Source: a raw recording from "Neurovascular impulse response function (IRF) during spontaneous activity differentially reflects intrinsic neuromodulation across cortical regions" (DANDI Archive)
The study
The authors image the dorsal cortex of awake, head-fixed mice through a wide-field microscope during spontaneous activity, and ask how neuronal activity, blood supply and release of norepinephrine or acetylcholine relate to each other across arousal states.

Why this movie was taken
It is one of many resting recordings, not chosen for what it shows; no stimulus is given. Male Thy1-jRGECO1a mouse with a GRAB acetylcholine sensor. One of two imaged hemispheres, front up, midline at right (possibly rotated or mirrored). Four simultaneous panels, left to right, brighter meaning more: neuronal calcium (-6.7 to +5.7% dF/F), acetylcholine (-3.4 to +2.4% dF/F), total hemoglobin change (blood volume; -2.0 to +3.2 uM), deoxyhemoglobin change (-3.7 to +4.5 uM). These are processed change-from-baseline movies, smoothed, masked to brain; 10 Hz, two frames averaged, so 0.2 s per frame, 0 to 37.4 s, excerpted from mid-run. Single cells are not resolved; scale not recorded. Vessel outlines or dimming in panels 1-2 can be artefacts. Motion and bleaching were not corrected for this clip. Measured separately: pupil diameter goes from 0.58 to 0.40 of eye diameter (run median 0.47); whisking stays low (0.04-0.11; run maximum 1.00).

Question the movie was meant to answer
How do calcium, acetylcholine and hemoglobin signals vary over time and across cortical regions at rest, and are they related to each other and to arousal?

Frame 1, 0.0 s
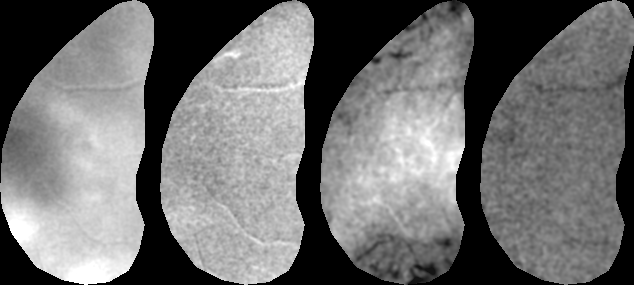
The dorsal cortex of this awake mouse is a sheet of connected areas, from frontal and motor cortex at the front, through somatosensory cortex, to visual cortex behind. jRGECO1a reports pooled calcium in Thy1-expressing excitatory neurons, and the GRAB sensor reports acetylcholine, released mainly by basal forebrain axons and known from other work to rise with arousal. Active neurons and glia normally signal arterioles to dilate, so blood volume rises about a second later and fresh inflow washes out deoxyhemoglobin; neuromodulators can also act on vessel tone. With no stimulus, the recording asks how these signals fluctuate and couple across areas and arousal.

At this moment activity differs by region: calcium is high in posterior and posterolateral cortex, probably visual and neighbouring areas, and low in a lateral patch, probably somatosensory. Acetylcholine looks almost uniform, apart from vessel outlines that are likely artefact. Blood volume does not match calcium: it is raised in central and medial cortex but low at the posterior pole, where neurons are active. Those vessels may not yet have responded, or they may follow other influences; one frame cannot tell. Deoxyhemoglobin is nearly flat, so no region shows a clear oxygenation change.

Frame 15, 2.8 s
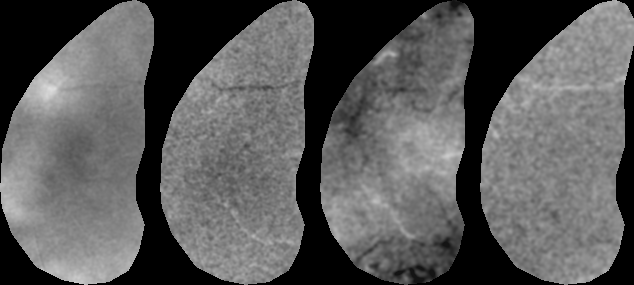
The cortex passes through a brief hyperemia that then subsides. Blood volume surges across central and medial cortex by 0.4 s and fades over the next second or two. Deoxyhemoglobin falls with it, lowest at 0.6 to 0.8 s and most sharply along surface vessels that are probably veins, since arteries carry little to wash out. By 2.8 s it is above its starting level, including along the anterior vein. This fits extra oxygenated inflow that then subsides, probably answering activity from before the clip.

Neurons change faster: calcium dips, then rises over most of the hemisphere at 0.8 s, strongest posterolaterally, before that focus fades and a spot appears in anterolateral cortex. The acetylcholine signal peaks with this broad activation and ends lower, perhaps reflecting waning arousal, but its vessel outlines flip opposite to deoxyhemoglobin, so residual blood absorption contributes.

The posterior pole takes part in the hyperemia, gaining about 1 uM by 0.4 s like the rest of the cortex and then losing it. Its low volume is mostly a lasting offset, so it is not evidence that these vessels ignore their neurons. One-frame dips in blood volume at 0.8 and 1.8 s are too fast for vessel tone and probably reflect motion.

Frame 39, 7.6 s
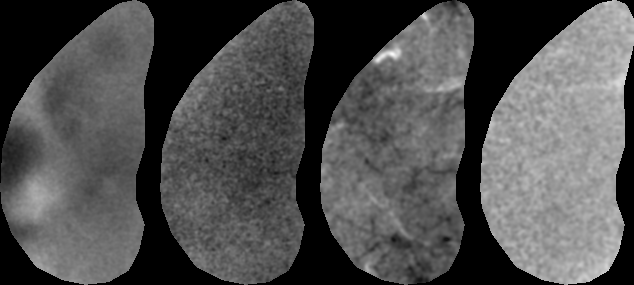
The cortex passes through a second, milder hyperemia and moves to more locally structured neuronal activity. Blood volume recovers by 4.6 s while deoxyhemoglobin falls from its 4.0 s high to a low at 4.8 s; central and medial volume is clearly reduced by 7.6 s. Medial and posterior calcium and the acetylcholine signal rise together at 3.6 to 3.8 s, about a second before this washout, so they may be linked. A cortex-wide blood-volume dip at 3.6 s largely reverses within 0.2 to 0.6 s, faster than vessel tone usually changes, so pulsation or motion is likelier there.

Calcium keeps shifting between areas in under a second, until at 7.6 s a strongly quiet lateral patch borders an active posterolateral one. These may be neighbouring sensory areas in opposite phases of slow spontaneous activity, which in other work grows as arousal falls. Blood volume does not mirror the new pattern, as expected if vessels respond late.

Acetylcholine signal fluctuates, then drops broadly to about its lowest level so far, deepest medially. The anterior vein's outline has almost gone from this signal as its deoxyhemoglobin contrast weakened, so the diffuse fall is not simply that artefact; falling cholinergic drive is plausible but unproven.

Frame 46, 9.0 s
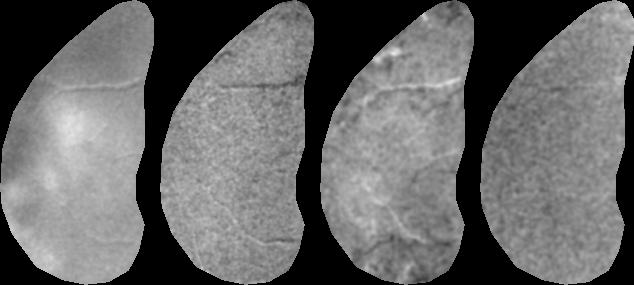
The cortex switches briefly from local bursts to broad activation. Lateral neurons, quiet at 7.6 s, fire the strongest lateral burst so far at 8.0 s and are quiet again by 8.2 s; an anterolateral focus is active at 8.4 s. At 8.6 s calcium steps up across central, medial and posterior cortex, and by 9.0 s it peaks in a central, probably somatosensory, area while frontal and lateral cortex stay lower. This looks like successive recruitment of connected areas, though a travelling wave is not shown.

The acetylcholine signal jumps over nearly the whole hemisphere in the same step, dips, then is high again at 9.0 s. The jump is larger than the accompanying hemoglobin change readily explains, so a cholinergic pulse may accompany the switch. Vessel outlines brighten at 8.8 s in this signal and in both hemoglobin signals, so motion or pulsation probably contributes then.

Deoxyhemoglobin starts to fall at 8.6 s and is lower cortex-wide by 9.0 s as central and posterolateral blood volume rises, which fits fresh inflow. The fall is far broader than the lateral burst a second earlier but matches the broad activation, so widespread neurons, a neuromodulator or a global vascular influence could each drive it. Falling hemoglobin absorption could also inflate the fluorescence rises.

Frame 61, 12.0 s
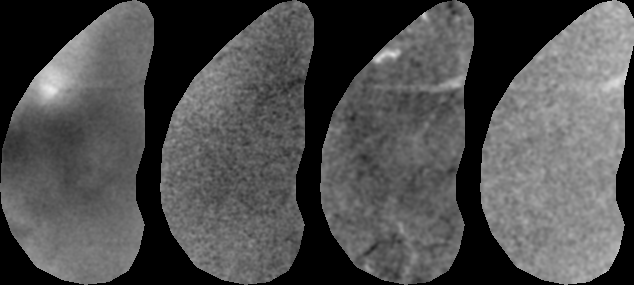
The cortex completes a brief washout and rebound. By 9.6 s, a second after the broad activation began, blood volume is high across most of the cortex while deoxyhemoglobin is at its low, deepest in the anterior vein, consistent with a surge of oxygenated inflow. Blood volume drops by 10.0 s, and deoxyhemoglobin overshoots by 10.8 s, probably as inflow slackens while oxygen use continues. The vein's deoxyhemoglobin excess then clears from its lateral branches first and lingers at the midline end, as expected if it drains medially. A deeper one-frame fall in blood volume at 10.6 s, everywhere at once, is probably motion or pulsation; the acetylcholine signal does not jump with it.

Central neurons quieten by 10.0 s, so their activation was transient. Lateral neurons are quiet at 10.4 s, strongly active at 11.6 s and quiet again at 12.0 s, when activity peaks anterolaterally, so local alternation continues. The washout, by contrast, is cortex-wide, as the activation and acetylcholine rise before it nearly were, so it needs no purely vascular origin, though one is not excluded.

Acetylcholine signal falls after 9.6 s and is low by 12.0 s, especially medially. Its vein outline reverses opposite to deoxyhemoglobin, so absorption contaminates it, though waning cholinergic drive may also contribute.

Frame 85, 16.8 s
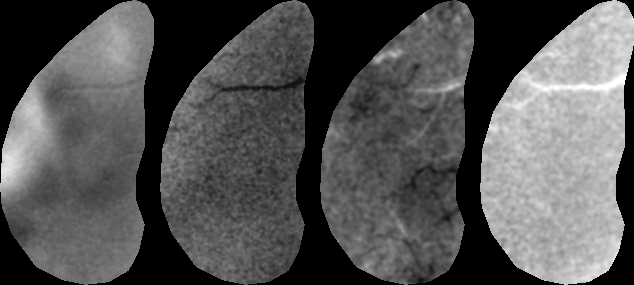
The cortex runs a second washout and rebound, about six seconds after the first, again just after a broad activation. At 14.6 s calcium steps up across central, medial and posterior cortex, sparing frontal and anterolateral areas, and the acetylcholine signal jumps everywhere by about 2% dF/F within 0.2 s. Deoxyhemoglobin builds until 14.4 s; blood volume surges nearly cortex-wide at 15.2 s, deoxyhemoglobin and its anterior vein contrast are low at 15.6 to 16.0 s, then both overshoot by 16.8 s as blood volume drops. Broad activation therefore precedes both washouts by about a second, which slow vasomotion alone would not predict.

Lateral neurons burst at 12.8, 14.4 and 16.6 to 16.8 s, with quieter phases between. The surge follows the second burst by 0.8 s and is strongest over the same lateral patch, so local coupling probably rides on the global change.

The acetylcholine jump leads the blood-volume surge by 0.6 s and fades while that surge and the deoxyhemoglobin fall continue. Absorption would not easily produce that, so a cholinergic pulse is plausible, although calcium rises in the same step and could leak into this signal. A branching posteromedial vessel stays low in blood volume without a deoxyhemoglobin outline, so it is probably an artery; it does not visibly constrict here.

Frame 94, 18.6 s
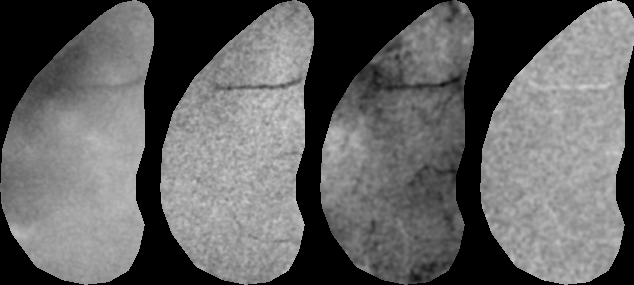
Lateral cortical neurons stay in fast alternation and show signs of propagation, until a broad activation takes over at 18.6 s. The 16.8 s burst shifts backward along the lateral edge, leaving only posterolateral activity by 17.4 s, with quiet cortex behind it. By 17.6 s the lateral patch is deeply quiet, then at 17.8 to 18.0 s it fires one of its strongest bursts, followed by anterolateral quiet at 18.4 s. A travelling wave or sequential recruitment through connected areas would both fit.

Blood volume rises over this same lateral patch by 17.6 s, about 0.8 s after the burst and while its neurons are silent, and stays raised. This second delayed match strengthens local neurovascular coupling. Deoxyhemoglobin already clears more widely after 18.0 s, the anterior vein fading, as inflow presumably recovers.

At 18.6 s calcium steps up across medial, central and posterior cortex and the acetylcholine signal jumps everywhere by about 2.3% dF/F. The anterior vein's blood-volume outline reverses in the same 0.2 s, too fast for vessel tone, so some motion or pulsation is likely. But anterolateral cortex stays quiet while medial cortex activates, and the 14.6 s jump came with little change in volume, so a joint neuronal and cholinergic event is at least as plausible.

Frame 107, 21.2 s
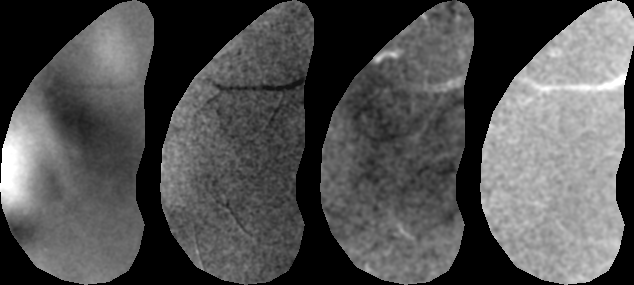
The cortex completes a third washout and rebound. Blood volume rises over the lateral patch at 19.0 s and across most areas by 19.4 s, after the 18.0 s lateral burst and the broad 18.6 s activation. Deoxyhemoglobin is lowest at 19.6 to 19.8 s, about a second after that activation, and by 20.0 s the anterior vein is fuller yet low in deoxyhemoglobin, so it carries better-oxygenated blood. Deoxyhemoglobin then overshoots by 21.2 s as volume declines. This cycle follows the last by about four seconds, not six, as did the broad activation before it, so activation rather than a fixed vasomotion rhythm may set the timing. A short anterolateral vessel, blood-rich again by 20.0 s, shows a deoxyhemoglobin outline at 21.2 s, so it is probably a vein.

Central and anterolateral neurons become deeply quiet by 20.8 s, while posterolateral and then frontal neurons activate. At 21.0 to 21.2 s lateral neurons fire intensely; their blood volume has not yet responded.

Acetylcholine signal falls until 20.0 s despite low deoxyhemoglobin, which absorption does not explain; calcium falls alongside it, so waning cholinergic drive and calcium crosstalk both fit. Its later dimming is confounded by rebound absorption, and its relative rise at the lateral edge could be local release or crosstalk.

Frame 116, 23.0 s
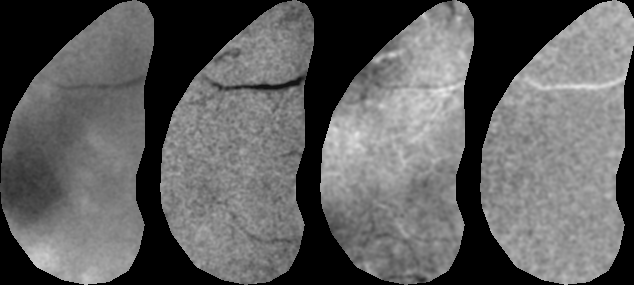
Lateral cortex fires two linked bursts and a fourth cortex-wide washout begins. After the 21.2 s burst, lateral neurons fall deeply quiet by 21.6 s while central patches activate, then fire intensely again at 22.0 s. Both bursts wrap around a less active core and coincide with a frontal focus, suggesting repeated co-activation of connected sensory and motor areas. By 22.4 s activity has shifted anterolaterally and the lateral patch is silent. From 22.6 to 23.2 s calcium rises moderately over medial and posterior cortex, a weaker version of the earlier broad activations.

Blood volume rises modestly over the lateral patch by 21.6 to 22.0 s, about 0.8 s after its first burst, then surges across central and frontal cortex at 23.0 s, a second after the stronger burst and 0.4 s after the broad rise, as deoxyhemoglobin falls. Anterolateral blood volume instead drops from 22.4 s, following that area's quiet at 21.6 to 22.0 s, which fits local coupling.

The acetylcholine signal mirrors lateral calcium without delay, raised at 22.0 s and reduced at 22.4 s, favouring crosstalk or local release. Its broad rise at 22.6 s, with the posterior calcium rise, precedes the main volume surge while deoxyhemoglobin is still high, so a cholinergic pulse is plausible.

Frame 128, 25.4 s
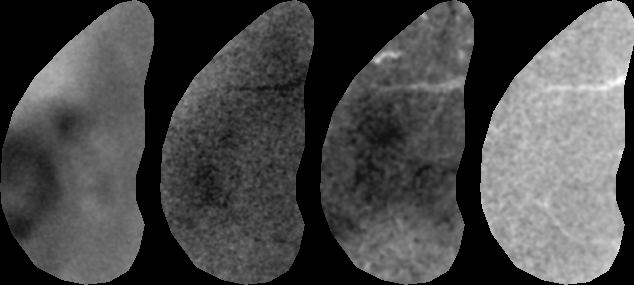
The cortex completes its fourth washout and rebound. Blood volume peaks at 23.4 s with the anterior vein full, and deoxyhemoglobin reaches its low near 23.8 s, then overshoots everywhere by 25.4 s as inflow presumably slackens. The last three lows are each about four seconds apart, which would suit slow vasomotion, but each also trails a broad rise in calcium and acetylcholine signal by about a second.

Neurons in an anterolateral focus fire strongly at 23.6 to 23.8 s, followed by deep quiet across lateral and central cortex at 24.0 to 24.4 s. Central and medial neurons recover for only one frame at 24.6 s; a sensorimotor patch is deeply quiet again by 24.8 s, and the lateral patch reaches one of its deepest silences, sharply bounded, at 25.2 s. Blood volume then falls furthest over much of the silenced territory by 25.0 to 25.4 s, about a second after the quiet, while the posterior pole is spared. This suggests that local coupling deepens the global decline.

Acetylcholine signal already falls by 23.8 s, while deoxyhemoglobin is low, so absorption does not explain it; calcium falls too, leaving waning cholinergic drive and crosstalk open. Its later, laterally deepest dimming is confounded by rebound absorption and possible calcium crosstalk.

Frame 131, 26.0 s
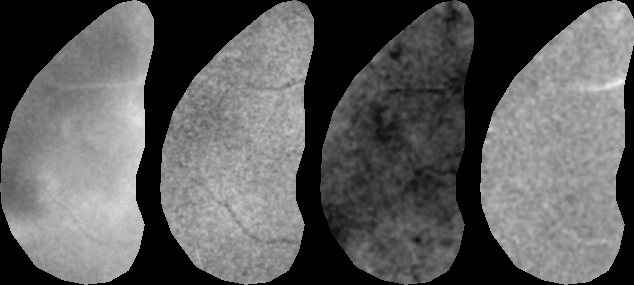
Lateral cortical neurons break their silence with a very brief burst, and then a broad activation begins as the deoxyhemoglobin rebound eases. The laterally quiet area of 25.4 s becomes strongly active by 25.6 s, while an anterior central focus beside it deepens in quiet. By 25.8 s the burst is over, leaving an anterolateral focus and a faint posterolateral one, which again fits sequential recruitment. The acetylcholine signal is raised along the lateral edge during the burst, consistent with crosstalk or local release.

At 26.0 s calcium rises strongly in medial, central and posterior cortex while it falls anterolaterally, and the acetylcholine signal rises almost everywhere. Such regional structure fits a neuronal and perhaps arousal-linked activation, like those at 14.6 and 18.6 s. In the same 0.2 s blood volume falls cortex-wide, the anterior vein's blood-volume outline reverses and the bright anterolateral vessel vanishes. Vessels cannot normally change tone so fast, so motion or pulsation probably accompanies the activation; a similar volume drop at 10.6 s brought no acetylcholine jump. Deoxyhemoglobin declines more gradually, with the vein's lateral branches clearing first. Any vascular response to the burst is not yet interpretable.

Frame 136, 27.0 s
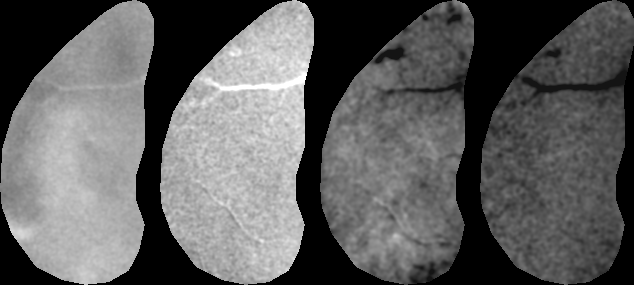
The cortex enters a fifth washout, about a second after the 26.0 s activation. Deoxyhemoglobin starts to clear from the anterior vein's lateral branches by 26.4 s, then toward the midline by 26.8 s, and is low cortex-wide at 27.0 s, consistent with oxygenated inflow draining medially. Blood volume is raised anterolaterally from 26.2 s, after anterolateral firing at 25.0 to 25.8 s, and over the lateral patch by 26.6 s, about a second after its 25.6 s burst, so local coupling may contribute.

Neurons keep alternating: a small lateral focus at 26.4 s expands by 26.6 s and fades by 26.8 s, before central, medial and posterior cortex activates at 27.0 s with the lateral edge less involved.

The 26.0 s blood-volume dip largely reversed by 26.2 s, favouring motion or pulsation as its cause. The final 0.2 s is similarly suspect, because the vein abruptly loses total hemoglobin too, while its outline and the whole acetylcholine signal brighten. A cholinergic pulse remains possible, since calcium rises in the same step, but falling absorption adds to the brightening here. The anterolateral vessel also darkens in deoxyhemoglobin, as a vein would.

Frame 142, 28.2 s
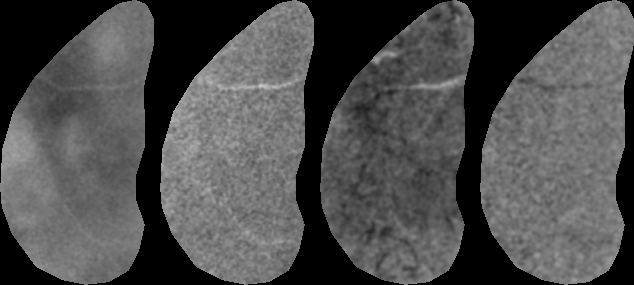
Central cortical neurons fire their most intense burst so far as the fifth washout peaks and then recovers. The broad activity of 27.0 s condenses into a focus just behind the anterior vein, probably sensorimotor cortex, which builds at 27.2 s, peaks at 27.4 s and collapses within 0.2 s. Lateral neurons take over at 27.8 s, and the burst site is quiet by 28.2 s, again resembling sequential recruitment, perhaps followed by local suppression.

Deoxyhemoglobin is lowest around 27.0 to 27.2 s, little more than three seconds after the previous low, so any vasomotion is irregular. It then rises as blood volume declines. The anterior vein fills while still low in deoxyhemoglobin, so it carries well-oxygenated blood. Blood volume falls around the burst site 0.8 s afterwards, much as elsewhere, so local coupling is not evident here.

The acetylcholine signal peaks at 27.2 s, so its 27.0 s rise was not just a momentary artefact. On top of this hemisphere-wide rise it is highest over the burst site at 27.2 to 27.4 s, which supports local release or calcium crosstalk. It fades from 27.4 s while deoxyhemoglobin is still low, so absorption is not the main reason; waning cholinergic drive or falling crosstalk would fit.

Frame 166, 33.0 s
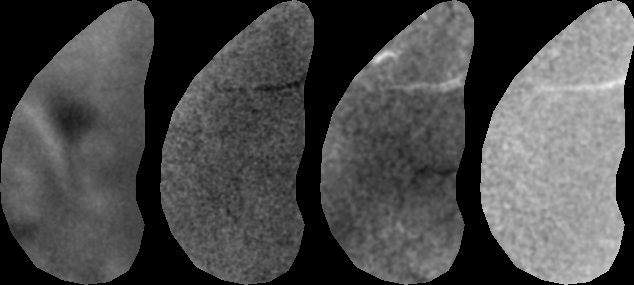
The cortex goes through a large deoxyhemoglobin rebound, another washout and a second rise. Neurons are widely quiet at 28.8 to 29.0 s, when blood volume is low. At 29.4 to 29.6 s posterior, medial and frontal neurons activate and the acetylcholine signal jumps; blood volume then recovers by 30.0 to 30.4 s. Deoxyhemoglobin, which peaks at 29.6 s about as high as near 17.4 s and fills the anterior and posterior veins, falls to a low at 31.0 s as deep as the one near 23.8 s. A broad activation is thus again followed by inflow.

A stronger activation at 30.8 to 31.2 s covers central, medial and posterior cortex and moves to anterolateral and lateral cortex by 31.4 to 31.8 s. It brings no clear further hyperemia: blood volume stays near or below its prior level and deoxyhemoglobin climbs to 33.0 s. Lateral quiet at 30.6 s precedes a local blood-volume dip by about 0.8 s, supporting local coupling. By 33.0 s the earlier sensorimotor burst site is deeply quiet beside an active lateral band.

Acetylcholine signal peaks at 30.8 s while deoxyhemoglobin barely changes, and is lower at 33.0 than at 29.8 s despite less deoxyhemoglobin. Absorption alone fits poorly; a cholinergic pulse is likelier, though calcium crosstalk remains possible.

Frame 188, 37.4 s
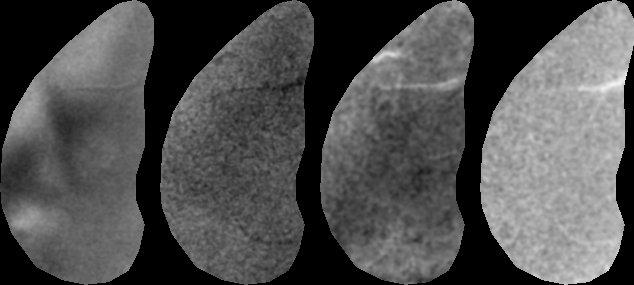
The cortex runs a washout in two steps and ends in rebound. Central calcium and the acetylcholine signal rise at 33.4 to 33.6 s, lateral blood volume by 33.8 s, and deoxyhemoglobin is low by 34.4 s, with the anterior vein's lateral end clearing before its midline end. Deoxyhemoglobin partly recovers, then a stronger anterolateral blood-volume surge, peaking at 35.8 s, clears the vein's branches by 36.2 s. It follows intense anterolateral firing at 34.6 to 34.8 s by about a second, the clearest local coupling of the clip, and the rest of the rise follows a broad central and medial activation at 35.4 s. By 37.4 s deoxyhemoglobin is high again and central blood volume low. The 35.2 s blood-volume dip reverses vessel outlines, so motion or pulsation is likelier than constriction.

Sensorimotor neurons fall quiet repeatedly, near 35.0, 36.6 and 37.4 s, ending between frontal and anterolateral activity and a silent lateral patch.

The acetylcholine signal steps up at 33.4 s while deoxyhemoglobin is still high, and by a larger amount at 35.4 s with no fall in deoxyhemoglobin. Absorption should not brighten it then, so cholinergic pulses are plausible, with calcium crosstalk the main alternative; the final fall remains confounded. A medial vessel, probably an artery, stays low in volume throughout.

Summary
Spontaneously active excitatory neurons in dorsal cortex signal to arterioles, whose dilation brings in oxygenated blood, while basal forebrain acetylcholine can adjust both neurons and vessels. Here neuronal calcium combined two patterns. Lateral, anterolateral and central areas, probably somatosensory and motor, alternated between bursts and quiet within 0.2 to 0.8 s, as in the lateral burst at 21.2 s and the central burst at 27.4 s. Every few seconds, central, medial and posterior cortex also activated together in one step, clearly at 8.6, 14.6, 18.6, 26.0, 29.4, 30.8 and 35.4 s and weakly at 22.6 s, and the acetylcholine signal jumped across the hemisphere with it.

Blood changed more slowly. Deoxyhemoglobin lows at 9.6, 15.6, 19.8, 23.8, 27.2, 31.0 and 36.2 s mostly came 0.8 to 1.6 s after a broad step, with blood-volume surges in between and rebounds afterwards. The anterior vein often cleared from its lateral end toward the midline, as expected if oxygenated blood drains medially. The acetylcholine signal was highest at 0.8 and 27.2 s and lowest at 14.4 and 17.8 s. Pupil size, measured separately, fell overall.

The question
The movie answers partly. Variation is clear: calcium differs sharply between areas, acetylcholine and deoxyhemoglobin vary more uniformly, and blood volume is intermediate. Coupling has two parts, resembling the local and global components described in mouse visual cortex [PMC4922613]. Once the hemisphere average is removed, local blood volume follows local calcium best about 1 s later (mean correlation about 0.35), with the same lag in four other recordings; the 34.8 s anterolateral burst is a clear case. The global part follows the broad steps, but not always: the 30.8 s step brought no clear further hyperemia.

The acetylcholine signal tracks calcium without delay (correlation 0.8), also locally, and opposes deoxyhemoglobin (-0.7), so crosstalk and absorption both confound it. Absorption alone does not explain the steps at 14.6 or 35.4 s. Apart from the first seconds, slow acetylcholine level hardly follows the pupil, which narrowed steadily. Whisking, though low, averaged higher in the 1.5 s periods with acetylcholine jumps (0.087 against 0.056), which suggests brief arousal or small movements; motion could contribute too.

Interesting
1. Broad neuronal and acetylcholine steps preceded most washouts. They may be brief arousal events: cholinergic axons carry a cortex-wide signal that tracks whisker movement [PMC10238096]. The order is well supported here, but deoxyhemoglobin was sometimes already falling, and the cause is open. Test: film face and brain motion at higher speed, and block cholinergic or adrenergic receptors.

2. Lateral activity shifted backward after 16.8 s, and bursts often left quiet behind or beside them. This could be travelling waves, sequential recruitment or surround inhibition. Alternation is clear; propagation is uncertain. Test: map areas by sensory stimulation, measure phase at a higher frame rate, and silence the lateral area optogenetically.

3. The acetylcholine signal rose before the volume surges at 15.2 and 23.0 s. Acetylcholine might promote hyperemia, as stimulating its basal forebrain source alters cortical flow partly through muscarinic receptors [PMC3681769], or simply accompany the neurons that do. Confidence is low. Test: repeat with a ligand-insensitive mutant sensor, then inhibit or stimulate basal forebrain cholinergic axons while recording blood volume and pupil.

